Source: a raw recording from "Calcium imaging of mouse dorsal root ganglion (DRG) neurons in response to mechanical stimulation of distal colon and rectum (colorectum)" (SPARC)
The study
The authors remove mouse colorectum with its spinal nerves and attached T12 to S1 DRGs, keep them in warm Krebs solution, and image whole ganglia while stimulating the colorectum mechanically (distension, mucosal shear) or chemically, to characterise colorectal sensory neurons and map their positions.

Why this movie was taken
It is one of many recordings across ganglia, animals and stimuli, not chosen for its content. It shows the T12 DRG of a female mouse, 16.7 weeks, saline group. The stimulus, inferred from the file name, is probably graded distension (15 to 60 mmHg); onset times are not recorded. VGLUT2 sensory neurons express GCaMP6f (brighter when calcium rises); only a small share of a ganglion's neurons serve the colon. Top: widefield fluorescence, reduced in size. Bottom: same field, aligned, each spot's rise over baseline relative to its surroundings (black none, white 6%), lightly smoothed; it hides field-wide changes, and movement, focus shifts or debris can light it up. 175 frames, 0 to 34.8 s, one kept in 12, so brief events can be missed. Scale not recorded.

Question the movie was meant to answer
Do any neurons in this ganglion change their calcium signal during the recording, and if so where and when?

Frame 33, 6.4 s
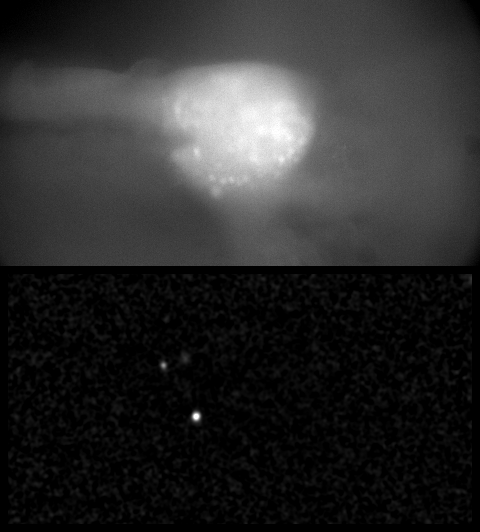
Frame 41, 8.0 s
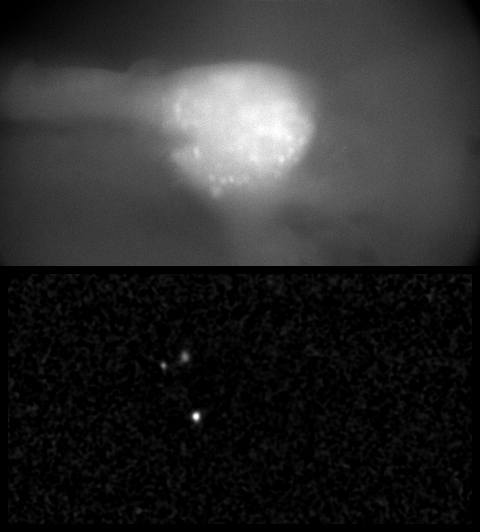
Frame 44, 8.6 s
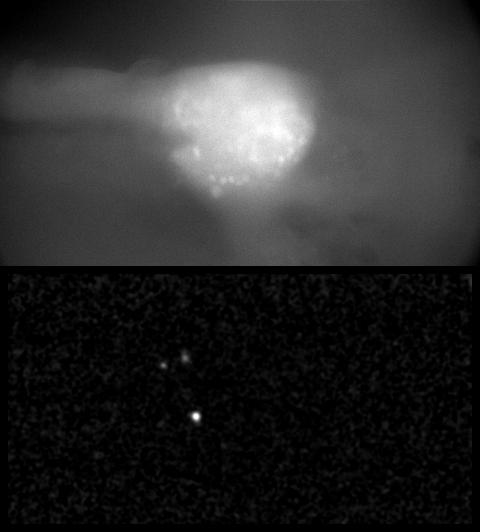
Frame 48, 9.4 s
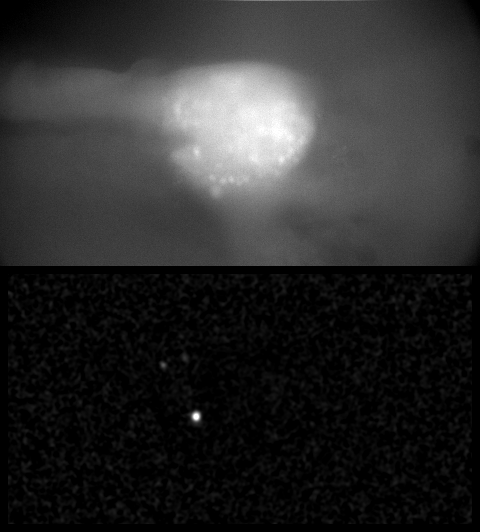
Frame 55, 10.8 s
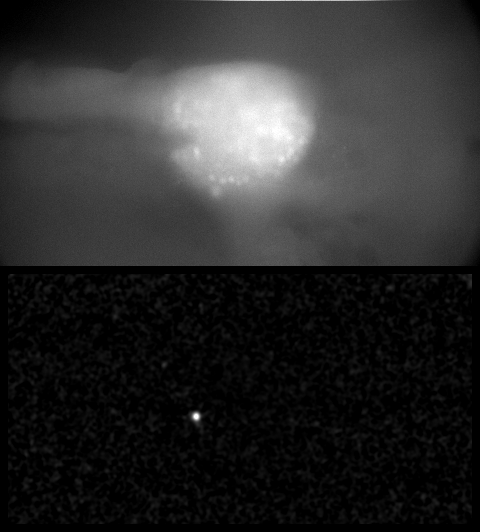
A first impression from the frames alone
Small ganglion movements are nearly evenly spaced and may be a hidden stimulus clock; several calcium events fall near step ends rather than step starts. The notes record shifts near 5.8, 12.0, 18.8 to 19.0 and 25.2 s, about 6.2 to 6.8 s apart, and return-like shifts near 23.5 and 30.0 s, each under 5 s after a step. This fits four distension steps of about 5 s, as expected for a 15 to 60 mmHg series. If the first two steps also lasted just under 5 s, their releases would be near 10.6 and 16.8 s, although no return movement was noted there. On that timeline the far-half site rises from about 11.0 s, the smaller trunk-side spot returns at 16.8 s, the trunk-side-half neuron starts at 23.2 to 23.6 s, and two sites rise near 31.6 to 31.8 s. Judging responses only against step onset would miss unloading or recoil responses, or firing driven by contraction after release. The alignment was found after the fact among few events, so chance is a serious alternative.

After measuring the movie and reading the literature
Ganglion jolts reveal pressure steps, not release-driven firing
In all five distension movies examined the sensory ganglion shifts slightly in a regular rhythm that matches the stepped inflation of the attached colon, but in this ganglion's two distension movies nerve-cell calcium rises were not shown to follow pressure release more often than chance.

What could not be tested comes first: there is no pressure log, and only one frame in 12 was available. The planned release test did not support the release claim, but it has low power.

The colon is still tethered to the ganglion by its nerves, so inflating it should tug the ganglion. The T12 ganglion shifts near 5.8, 12.2, 18.8 and 25.2 s, with returns near 10.8, 23.5 and 30.0 s; the last pair is 0.8-0.9 px, the others about 0.2 px. A four-box fit gives a 4.8 s hold every 6.4 s. The return near 17 s is not seen, and an automatic detector found 5 of 8 edges. The vignette and an object at the image edge stayed nearly still in 2 of 2 movies tested, while the ganglion moved fully; cruder fits had been ambiguous.

A similar rhythm appears in 4 of 4 other distension movies, one only through motion-locked intensity, and not in the 1 shear movie. The source Methods state 5-s steps at 15 to 60 mmHg, and the Figure 3C caption says frame shifts from a distension protocol are plotted. The clock is therefore real, but it is the authors' known motion artefact. What is left as new is its practical use.

Of the five calcium onsets listed, three are confirmed and the two at 31.6-31.8 s are not above noise. Rises at about 0.6, 1.4 and 7.5 s were left out. Of 12 rises after 4 s, 3 lie within 0.8 s of a release (p=0.50), or 4 with an edge case (p=0.12). In lyr1_2 it is 3 of 15 (p=0.53); pooled, 7 of 27 (p=0.27). Each of the three aligned cells matched one release only, and none repeated in lyr1_2, which is at another focal plane. One cell was irregularly active in 3 of 3 movies, including shear.

Against this reading: all 4 strict rises in lyr1_2 fall between 0.4 s before and 2.4 s after the last release (post hoc, p=0.03; with the main movie 4 of 6, p=0.05). They are equally late relative to the fourth step, and the main movie shows nothing similar. Four truly locked events in twelve would be detected only half the time.

Could processing create this? Positions and traces came from the raw top panel. Size reduction limits precision, and keeping one frame in 12 limits timing to 0.2 s and may hide brief events, but neither makes steps that recur across distension movies. The bottom panel's smoothing and alignment can blur onsets and light up moving edges; many 1-2% sites in the L1 and L6 movies are such artefacts.

Conclusion: clock confirmed in five distension movies and essentially known; release-driven firing not shown, not excluded.

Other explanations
A. Release, recoil or after-contraction responses. For: 3 onsets in the main movie within about 0.6 s of modelled releases; in lyr1_2 4 of 4 strict rises at 30.1-32.7 s around the last release at 30.4 s (post hoc window, p=0.03). Against: planned tests at chance in both movies; nothing comparable after the last release in the main movie (0 of 2 strict events); the lyr1_2 delays spread from about -0.3 to +2.3 s and one starts at or before release; (211,114) starts at or before its movement. About 12%.
B. Delayed responses to a step. For: the lyr1_2 cluster is also 4.5-7 s after step 4 began, and release and step times are fixed to each other, so the two cannot be separated; (211,114) peaks in step 4. Against: (211,114) starts about 2 s before step 4. About 8%.
C. Motion or focus artefact as the calcium spots. Real for many 1-2% sites in the L1 and L6 movies, which switch with the clock in both directions. Unlikely for the main movie's named cells, which vary slowly and do not follow the boxes, though motion explained up to 0.75 of some traces' variance, mostly through slow trends.
D. Camera shake or spontaneous gut contraction as the movement. Optics stay put in 2 of 2 movies tested; contraction should not repeat the same hold and period across animals. Under 5%.
Positive control: the L6 neuron (364,139) rose within about 0.3 s of 2 step onsets, one of them with a wide interval (12.3-14.9 s).

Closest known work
Nearest: PMC7991386, opened. Same laboratory, preparation and 5-s steps; it measures frame shifts in a distension protocol (Fig 3C caption) in order to remove them. What is left as new: only the practical use of that movement to recover missing stimulus times in the deposited files, plus a negative, low-powered release test in two movies.
PMC6513768, opened in passages: earlier L5-S1 study with the same 5-s steps; says DRG translation must be kept to a few microns; no release responses in the passages read.
PMC3791392, opened in passages: stretch-activated calcium transients in mouse colon afferent endings; nothing on release in the passages read.
Searches for off or deflation responses and for motion as a stimulus marker gave no direct match in titles and openings; this is not proof of absence.

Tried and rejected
Step detector alone: found 5 of 8 edges, so a four-box fit was used (it is flexible, hence the shear movie as control). Camera shake: crude regional fits suggested background and corners moved too; comparison with a synthetic 0.8 px shift resolved this for the vignette. Simultaneous focal planes as the reason lyr1_2 shares the clock: unlikely, because cell (196,150) behaves differently in the two movies. 20200625 L6 automatic events: dominated by motion-locked jumps, not used. Events at 31.6-31.8 s: not above noise. Low-threshold event lists (z above 4.6) probably include some noise; strict lists are too short (6 events) to decide.

